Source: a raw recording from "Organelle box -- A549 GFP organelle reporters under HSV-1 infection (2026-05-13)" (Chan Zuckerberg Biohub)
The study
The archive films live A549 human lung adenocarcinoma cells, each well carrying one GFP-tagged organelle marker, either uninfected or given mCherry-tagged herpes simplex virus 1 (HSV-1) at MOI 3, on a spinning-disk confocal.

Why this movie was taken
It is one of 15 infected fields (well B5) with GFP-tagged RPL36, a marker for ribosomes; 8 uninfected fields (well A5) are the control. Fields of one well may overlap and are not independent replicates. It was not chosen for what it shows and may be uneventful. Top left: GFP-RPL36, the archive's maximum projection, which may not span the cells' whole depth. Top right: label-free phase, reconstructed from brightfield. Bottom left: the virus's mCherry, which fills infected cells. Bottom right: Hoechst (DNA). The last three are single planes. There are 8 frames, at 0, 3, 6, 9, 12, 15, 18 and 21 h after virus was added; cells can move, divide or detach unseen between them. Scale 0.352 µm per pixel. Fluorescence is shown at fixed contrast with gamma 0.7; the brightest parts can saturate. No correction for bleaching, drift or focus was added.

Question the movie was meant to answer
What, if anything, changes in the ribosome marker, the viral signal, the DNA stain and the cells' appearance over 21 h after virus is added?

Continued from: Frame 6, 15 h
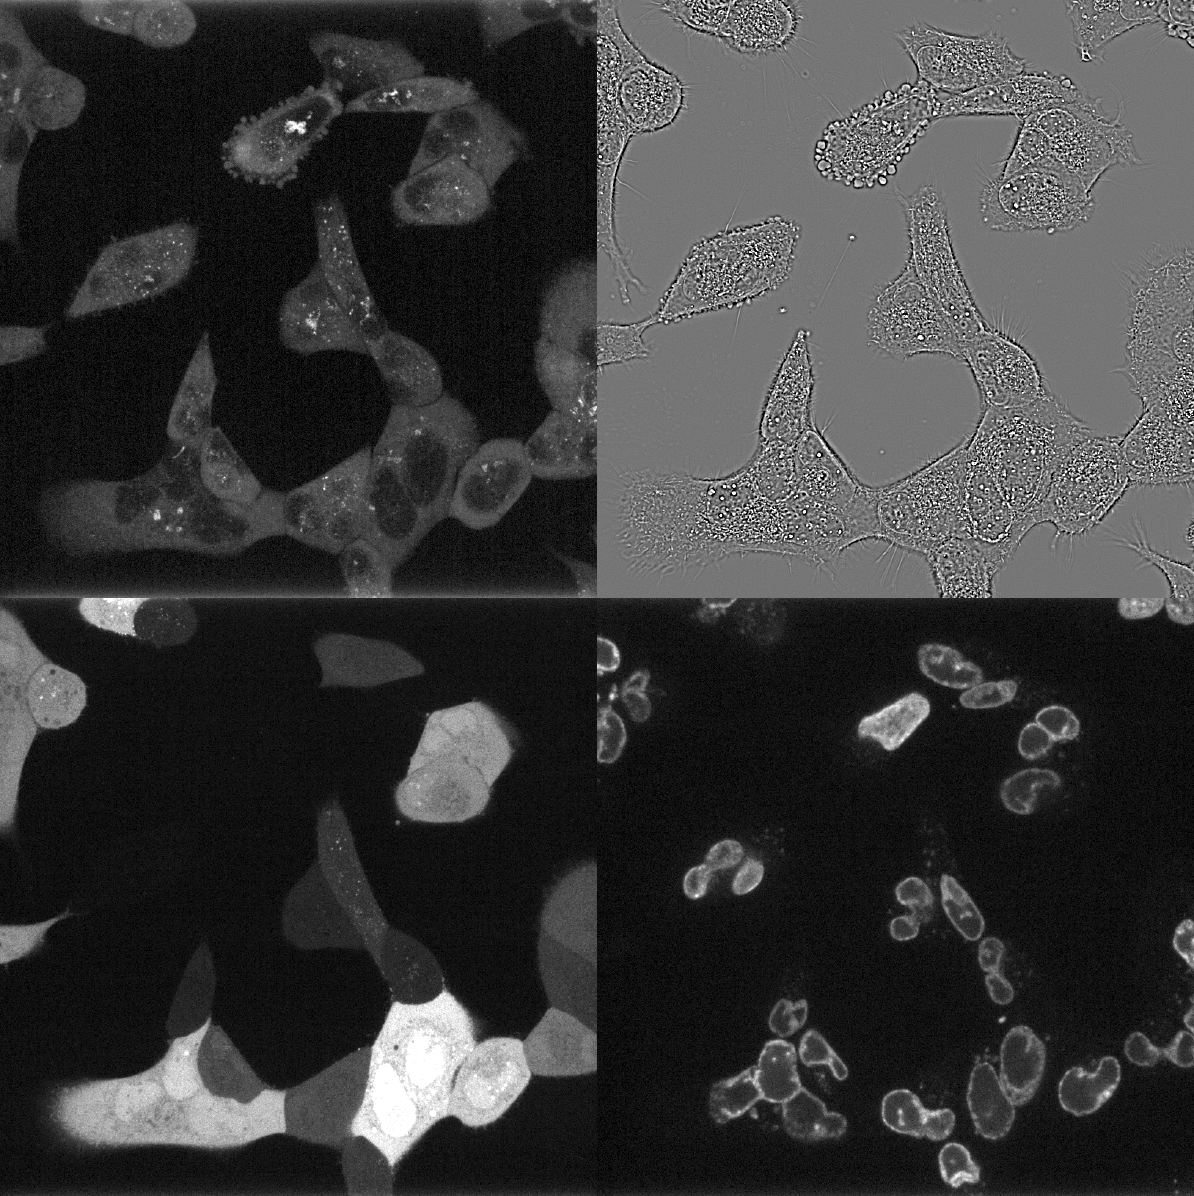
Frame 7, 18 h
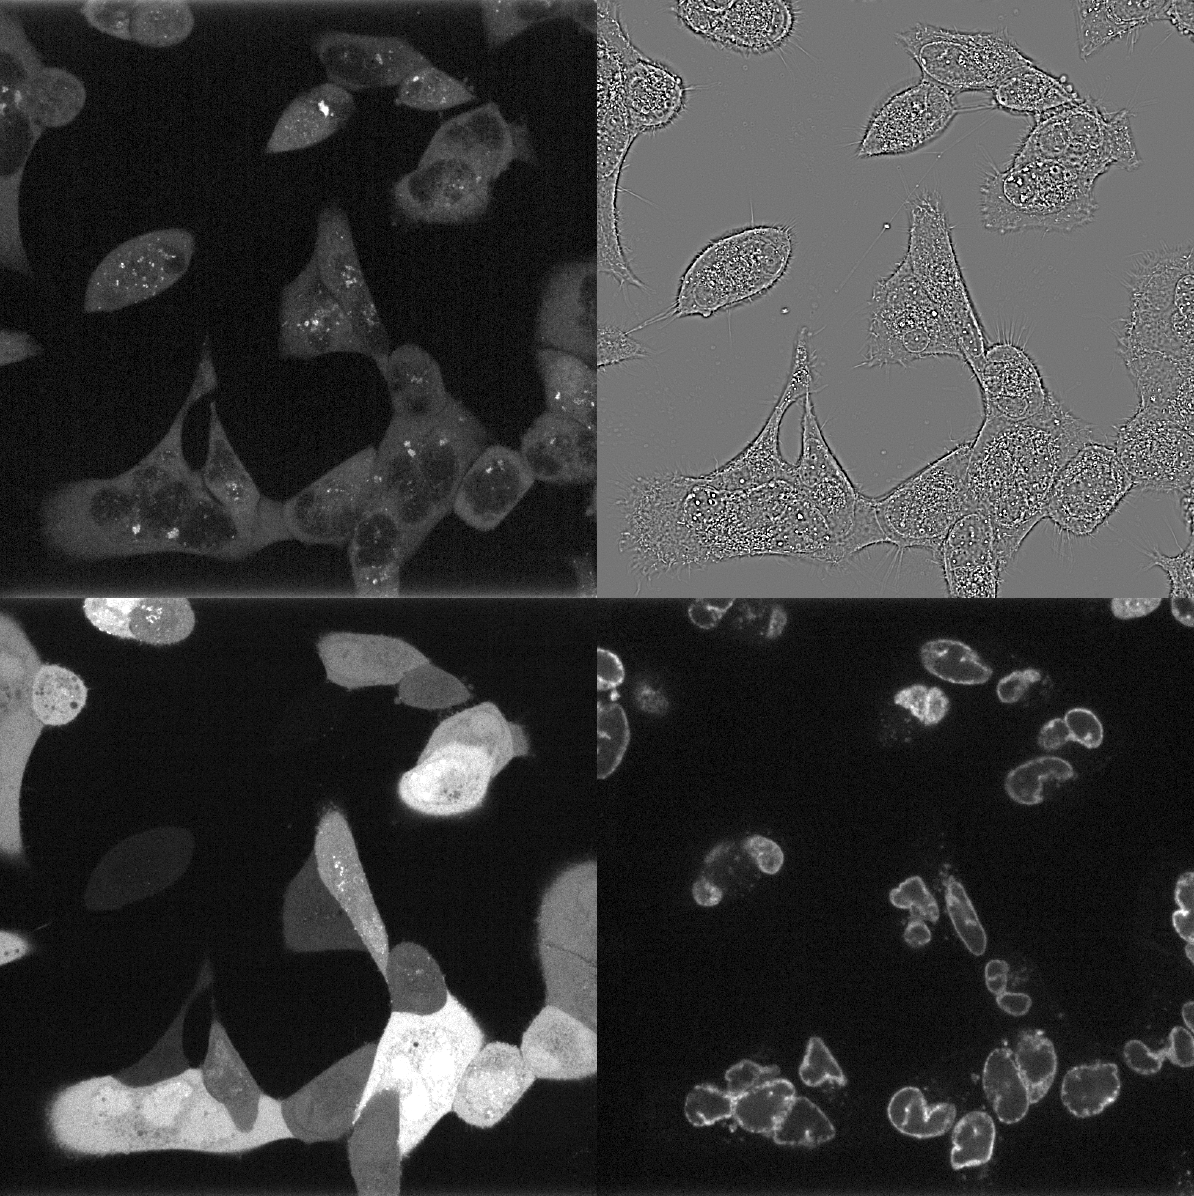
Viral expression has now reached nearly every cell, but at very different rates. The isolated left cell, whose nucleoli had faded while its mCherry was only a trace, is now faintly positive, supporting nucleolar disruption at the very start of detectable expression. The smaller cell of the top pair has also turned on. The lower cell of the upper-right pair has overtaken its earlier-starting partner, and the elongated central cell has far outpaced its neighbour, so output depends on more than start time, perhaps on viral genome dose or host-cell state.

The lower-left multinucleate domain now concentrates mCherry in its nuclei, repeating the lower-middle pattern and suggesting a later stage of viral product accumulation. Bright mCherry puncta in the elongated cell lie near RPL36 specks; shared vesicles or autofluorescence are possible.

The formerly blebbing top cell has lost its blebs, contracted and gained a mCherry trace just above background, yet it keeps a bright nucleolus and Hoechst that still fills its nucleus. In this cell the reporter comes before clear nuclear change, so the order differs between cells. Cytoplasmic RPL36 persists and positive cells remain attached, so infection has not yet caused visible lysis.

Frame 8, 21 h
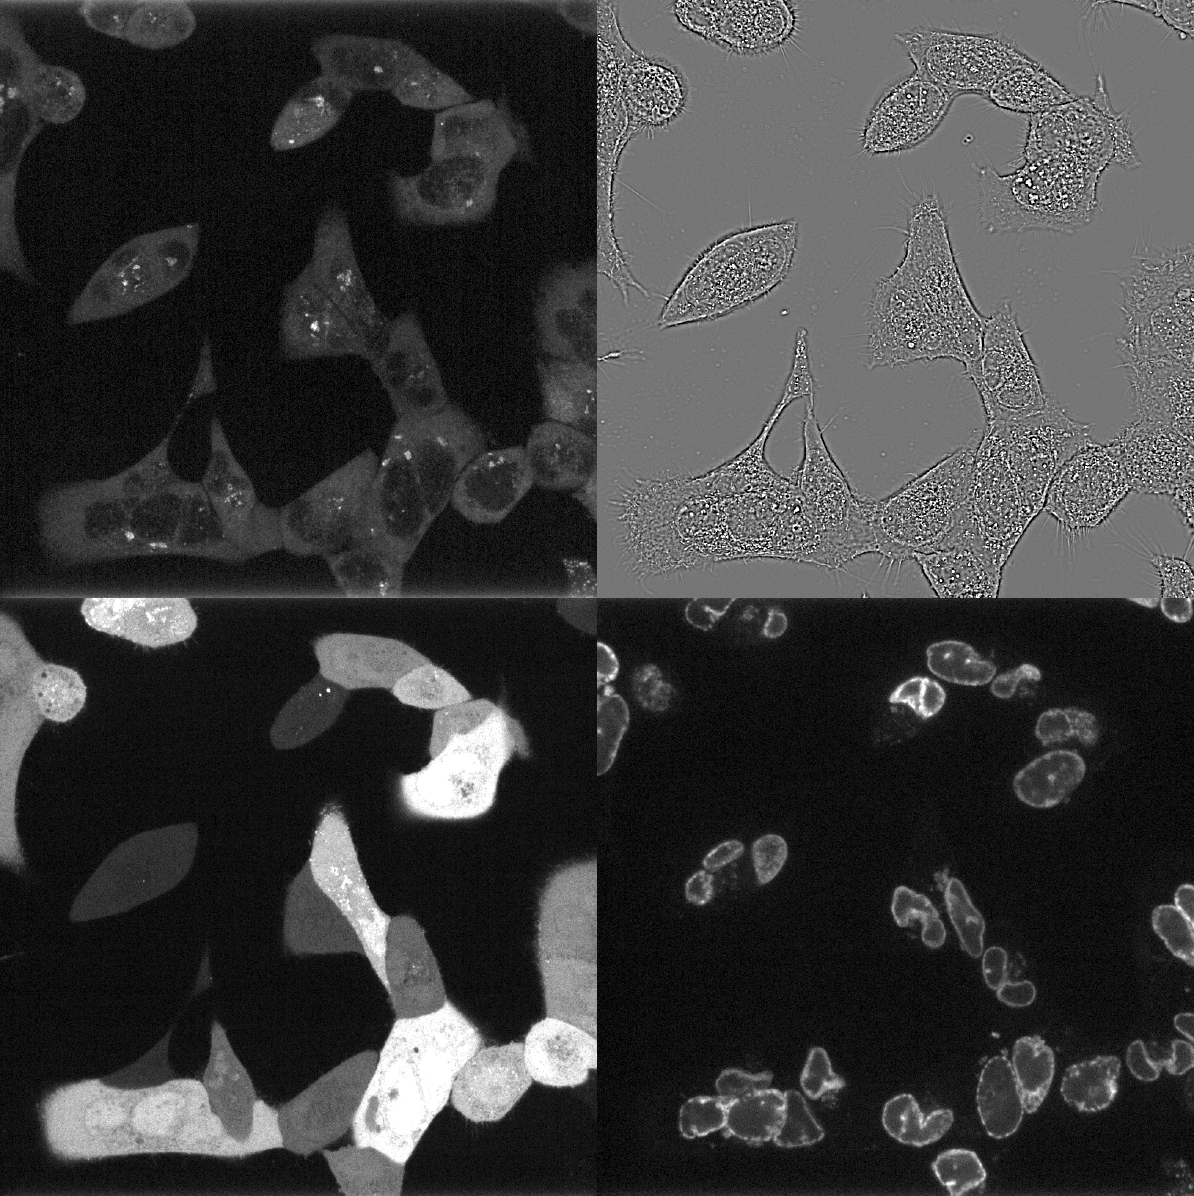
Infection has advanced in the late top cell: its mCherry trace has become a clear faint glow, its bright nucleolus has shrunk and dimmed, and its lumpy Hoechst has become a bright rim with septa around cleared spaces. Here the reporter was detectable before the nucleus visibly changed. Delayed expression or spread from neighbours could explain the late start. A cell at the top-right corner has also turned on and shows a Hoechst rim, while the nucleus beside it, cut off by the field edge, is still filled and without clear mCherry.

Elsewhere output accelerates unevenly. The smaller cell of the top pair has overtaken its larger neighbour, and the lower right-edge cell has brightened strongly, while the isolated left cell and the elongated cell's neighbour stay dim. At the top-left edge, two unequal mCherry domains have become more alike; the dimmer one rose while the brighter one did not fall, so it more likely caught up than mixed by fusion. Sharp borders persist elsewhere, arguing against widespread fusion.

Cytoplasmic RPL36 remains while most nuclei lack strong nucleoli, consistent with lost assembly but retained ribosomes. Cells stay attached without evident lysis. Three uninfected fields at this age have nearly closed sheets with bright nucleoli and mostly filled nuclei, so the changes here go with infection.

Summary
Large ribosomal subunits are assembled in the nucleolus and exported to the cytoplasm, where HSV-1 needs them to translate its proteins; its DNA is known to replicate in the nucleus. At 0–3 h, the A549 cells showed both ends of the ribosome route, with bright RPL36 nucleoli and filled cytoplasm, and no mCherry. By 6 h the cells had retracted, leaving fibres and blebs, with only a mCherry trace in a few cells. By 9 h several cells clearly expressed mCherry, two domains had probably formed by cell fusion, and many positive nuclei had thin Hoechst rims around cleared interiors and faded nucleoli. These changes spread at 12–15 h, sometimes while mCherry was absent or barely detectable. By 18 h nearly every cell was positive, at very different levels; the late top cell had a mCherry trace at 18 h and lost its strong nucleolus by 21 h. Nucleolar assembly was probably failing while ribosomes already made remained in the cytoplasm; HSV-1 is known to redistribute nucleolar proteins (PMC3019417). Blebbing subsided as mCherry rose, and most cells stayed attached without evident lysis.

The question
All four readouts change. mCherry rises from none (0–3 h) through a trace (6 h) to nearly all cells (18–21 h). Hoechst moves from filled nuclei to rims (from 9 h). Bright RPL36 nucleoli become weak or scattered (12–21 h): the brightest nuclear RPL36 falls by about half over the movie, against 5–25% in three uninfected fields. Cytoplasmic RPL36 dims by about 45%, against 23–30% uninfected. Up to 12 h the two match, so that early loss is not infection-specific and bleaching probably contributes; the extra loss from 15 h goes with infection. Cells cover 58% of the field at 0 h and 29% at 21 h with a similar number of nuclei, whereas uninfected fields grow to 81–86% cover with more nuclei. The uninfected fields received the same imaging but come from one other well, so the contrast ties retraction and nuclear change to infection without showing which viral step causes them.

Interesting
1. Nuclear change and reporter did not keep a fixed order. A blebbed cell above the lower-middle group lost its bright nucleoli by 9 h, before detectable mCherry, and the isolated left cell lost them by 15 h with only a trace. The top cell instead had a mCherry trace at 18 h with a bright nucleolus. Early viral proteins may act before the reporter accumulates in some cells. Confidence is moderate. Image every 15 minutes, stain for ICP4 and ICP8, and block viral DNA replication.

2. Retraction and blebbing came before strong mCherry. Retraction appeared by 6 h in three infected fields and in none of three uninfected ones, and cells blebbing at 12–15 h smoothed as they became positive. Infection before detectable reporter is the likelier cause, acting perhaps through contractility. Confidence is fairly high for the order, low for the mechanism. Track single cells at short intervals, use UV-inactivated virus and inhibit ROCK.

3. Viral output was uneven, and mCherry later concentrated in the nuclei of strong expressers. The lower cell of the upper-right pair overtook its earlier-starting partner. Genome dose or host state could set the rate. Confidence is high for the pattern, low for the cause. Vary MOI and count viral genomes by FISH in tracked cells.

